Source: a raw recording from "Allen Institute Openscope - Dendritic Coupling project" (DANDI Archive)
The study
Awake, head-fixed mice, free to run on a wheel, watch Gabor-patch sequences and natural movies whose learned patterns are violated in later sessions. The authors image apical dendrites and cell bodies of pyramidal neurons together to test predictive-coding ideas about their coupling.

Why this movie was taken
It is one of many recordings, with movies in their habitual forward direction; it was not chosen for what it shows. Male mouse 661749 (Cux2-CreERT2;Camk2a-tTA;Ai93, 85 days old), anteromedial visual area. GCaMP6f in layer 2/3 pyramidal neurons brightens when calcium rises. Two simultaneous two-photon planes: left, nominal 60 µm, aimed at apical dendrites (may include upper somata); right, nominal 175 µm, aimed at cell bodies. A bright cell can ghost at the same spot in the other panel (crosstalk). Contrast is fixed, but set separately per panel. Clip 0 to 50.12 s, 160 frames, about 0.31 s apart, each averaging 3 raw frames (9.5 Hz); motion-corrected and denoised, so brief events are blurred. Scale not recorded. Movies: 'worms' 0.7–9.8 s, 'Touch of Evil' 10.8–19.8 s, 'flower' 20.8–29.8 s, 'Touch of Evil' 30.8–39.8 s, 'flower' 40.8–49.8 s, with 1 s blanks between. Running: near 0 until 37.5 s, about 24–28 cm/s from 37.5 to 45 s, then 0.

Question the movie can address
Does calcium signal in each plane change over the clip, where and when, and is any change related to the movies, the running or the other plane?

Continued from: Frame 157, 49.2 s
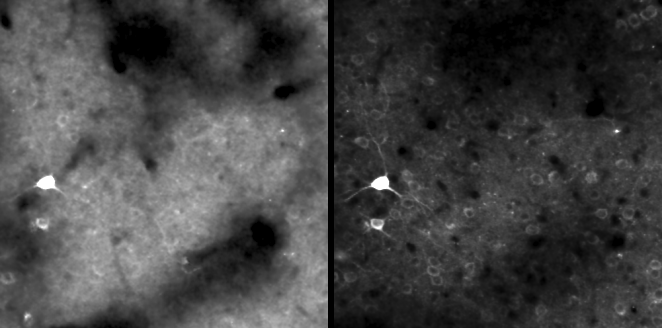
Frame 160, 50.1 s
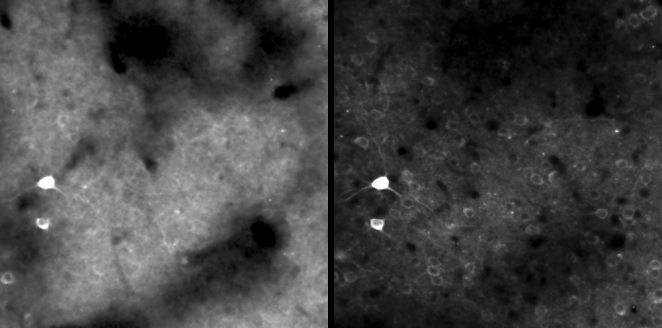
The lower bright deep neuron carries its burst to a peak and then probably stops spiking or slows as "flower" ends. Its soma rises further from 49.2 to 49.5 s as its dendrites reach their clearest, fitting backpropagating spikes. The dendrites fade from 49.8 s while the soma stays bright, as expected if thin branches clear calcium faster. The rise began before the movie ended at 49.8 s, so movie offset did not trigger it. Its shallow copy follows, probably as crosstalk.

Puncta beyond the lower vessel flare in both planes at 49.5 s and fade by 50.1 s. The deep one has a weaker shallow copy, but the brightest shallow one sits beside it without a deep match, so a process crossing both planes is possible. The shallow lower-edge soma dims steadily from 48.9 s and is faint by 49.8 s, close to the pace after its earlier bursts, so calcium clearance is enough to explain it.

The diffuse glow of both planes has sunk by roughly 1% since running stopped, but no abrupt broad change ends the clip. The "Touch of Evil" group remains the best candidate for a scene response, although it also stirred in "flower"; cross-plane dendritic coupling stays unproven.

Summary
Layer 2/3 pyramidal neurons combine feedforward and feedback input. GCaMP6f reports calcium entering during their spikes and dendritic events, then fades over a second or so. Here a sparse, shifting set of neurons fired briefly while most stayed dim. One deep neuron was already clearing calcium at 0–3 s. A small deep group fired at 14.2–15.4 s and again at 33.7–35.9 s, about 4 s into each "Touch of Evil"; two of its cells also co-fired weakly at 22.1 s in "flower". A far-side group of four fired together at 8.8 s in "worms", 29.0 s in "flower" and, most strongly, 38.8–39.4 s in "Touch of Evil" during running, with a weak repeat at 41.0 s. The persistently bright deep neuron burst with its dendrites near 33, 42 and 48 s. Upper somata in the shallow plane fired separately, notably one at 8.5, 18.3 and 48.7 s and one with two bursts at 40.3–42.9 s. Several cells' dendrites dimmed before their somata, probably because thin branches clear calcium faster. The lower bright neuron burst again at 48.9–50.1 s.

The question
The movie answers partly. Calcium changed in both planes, mostly locally and briefly. The best evidence for a movie response is the deep group firing at matching times in both "Touch of Evil" showings, but this did not generalise. In recordings of the same field 8 and 31 days later, probably the same cells again fired together, yet not near 4 s in any of three forward showings. An ensemble that sometimes coincides with a scene is therefore at least as likely as scene tuning. "Flower" showed no clear repeat.

Running caused no immediate population change. Deep events did become more frequent, about 11 onsets per 2.5 s during running against about 3 before 32.5 s and 8 just before it, so the rise began while the mouse was nearly still. The diffuse glow of both planes was about 1% higher during running and sank after 45.0 s. It drifted by as much near 9 s with the mouse still, and the tissue texture changed with running, as expected from the axial shifts reported in running mice (PMC7318612). One bout cannot separate these causes.

Many shallow signals copied deep somata at roughly 10–16% of their strength, so they are probably crosstalk. Unmatched shallow processes (33.1, 44.8, 47.9 s) are only weak coupling candidates. Two shallow puncta that twice flashed with a deep punctum elsewhere (0.9–1.3 and 21.4–22.1 s) are another; coupling is unresolved.

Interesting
1. The far-side group fired together during three different movies, twice still and once running, and most of its cells probably co-fired again in both later recordings. It could be a recurring ensemble sharing input. I am fairly sure of the co-firing and moderately sure that the ensemble lasts. In the later recordings it fired about 0.5 s after "Touch of Evil" began, which it did not do here, so what recruits it is open. Rare abnormal synchronous events have been reported in this genotype (1 of 7 mice, PMC5604087), but those usually cover large areas, unlike these few cells. Longer recordings in darkness and across many repeats, compared with shuffled event times, would test this.

2. Two shallow puncta and one deep punctum flashed together just after "worms" and the first "flower" began, but not at the other movie onsets. They could be branches of one cell spanning both planes, or separate cells sharing an onset input. Confidence is low. Tracing them in a z-stack, then imaging faster with sparse labelling, would help.

3. The persistently bright neuron, filled across its nucleus, still produced bursts that lit up its dendrites (33.1, 41.9, 47.9 s). Signal filling the nucleus may therefore not mean a silent cell. A cell at the same place is still bright 8 and 31 days later and was still bursting at 8 days, which argues against rapid decline. I am confident that it responds, but unsure whether it is healthy. Calcium-independent measurement of expression and targeted electrical recording could distinguish high expression, raised resting calcium and damage.

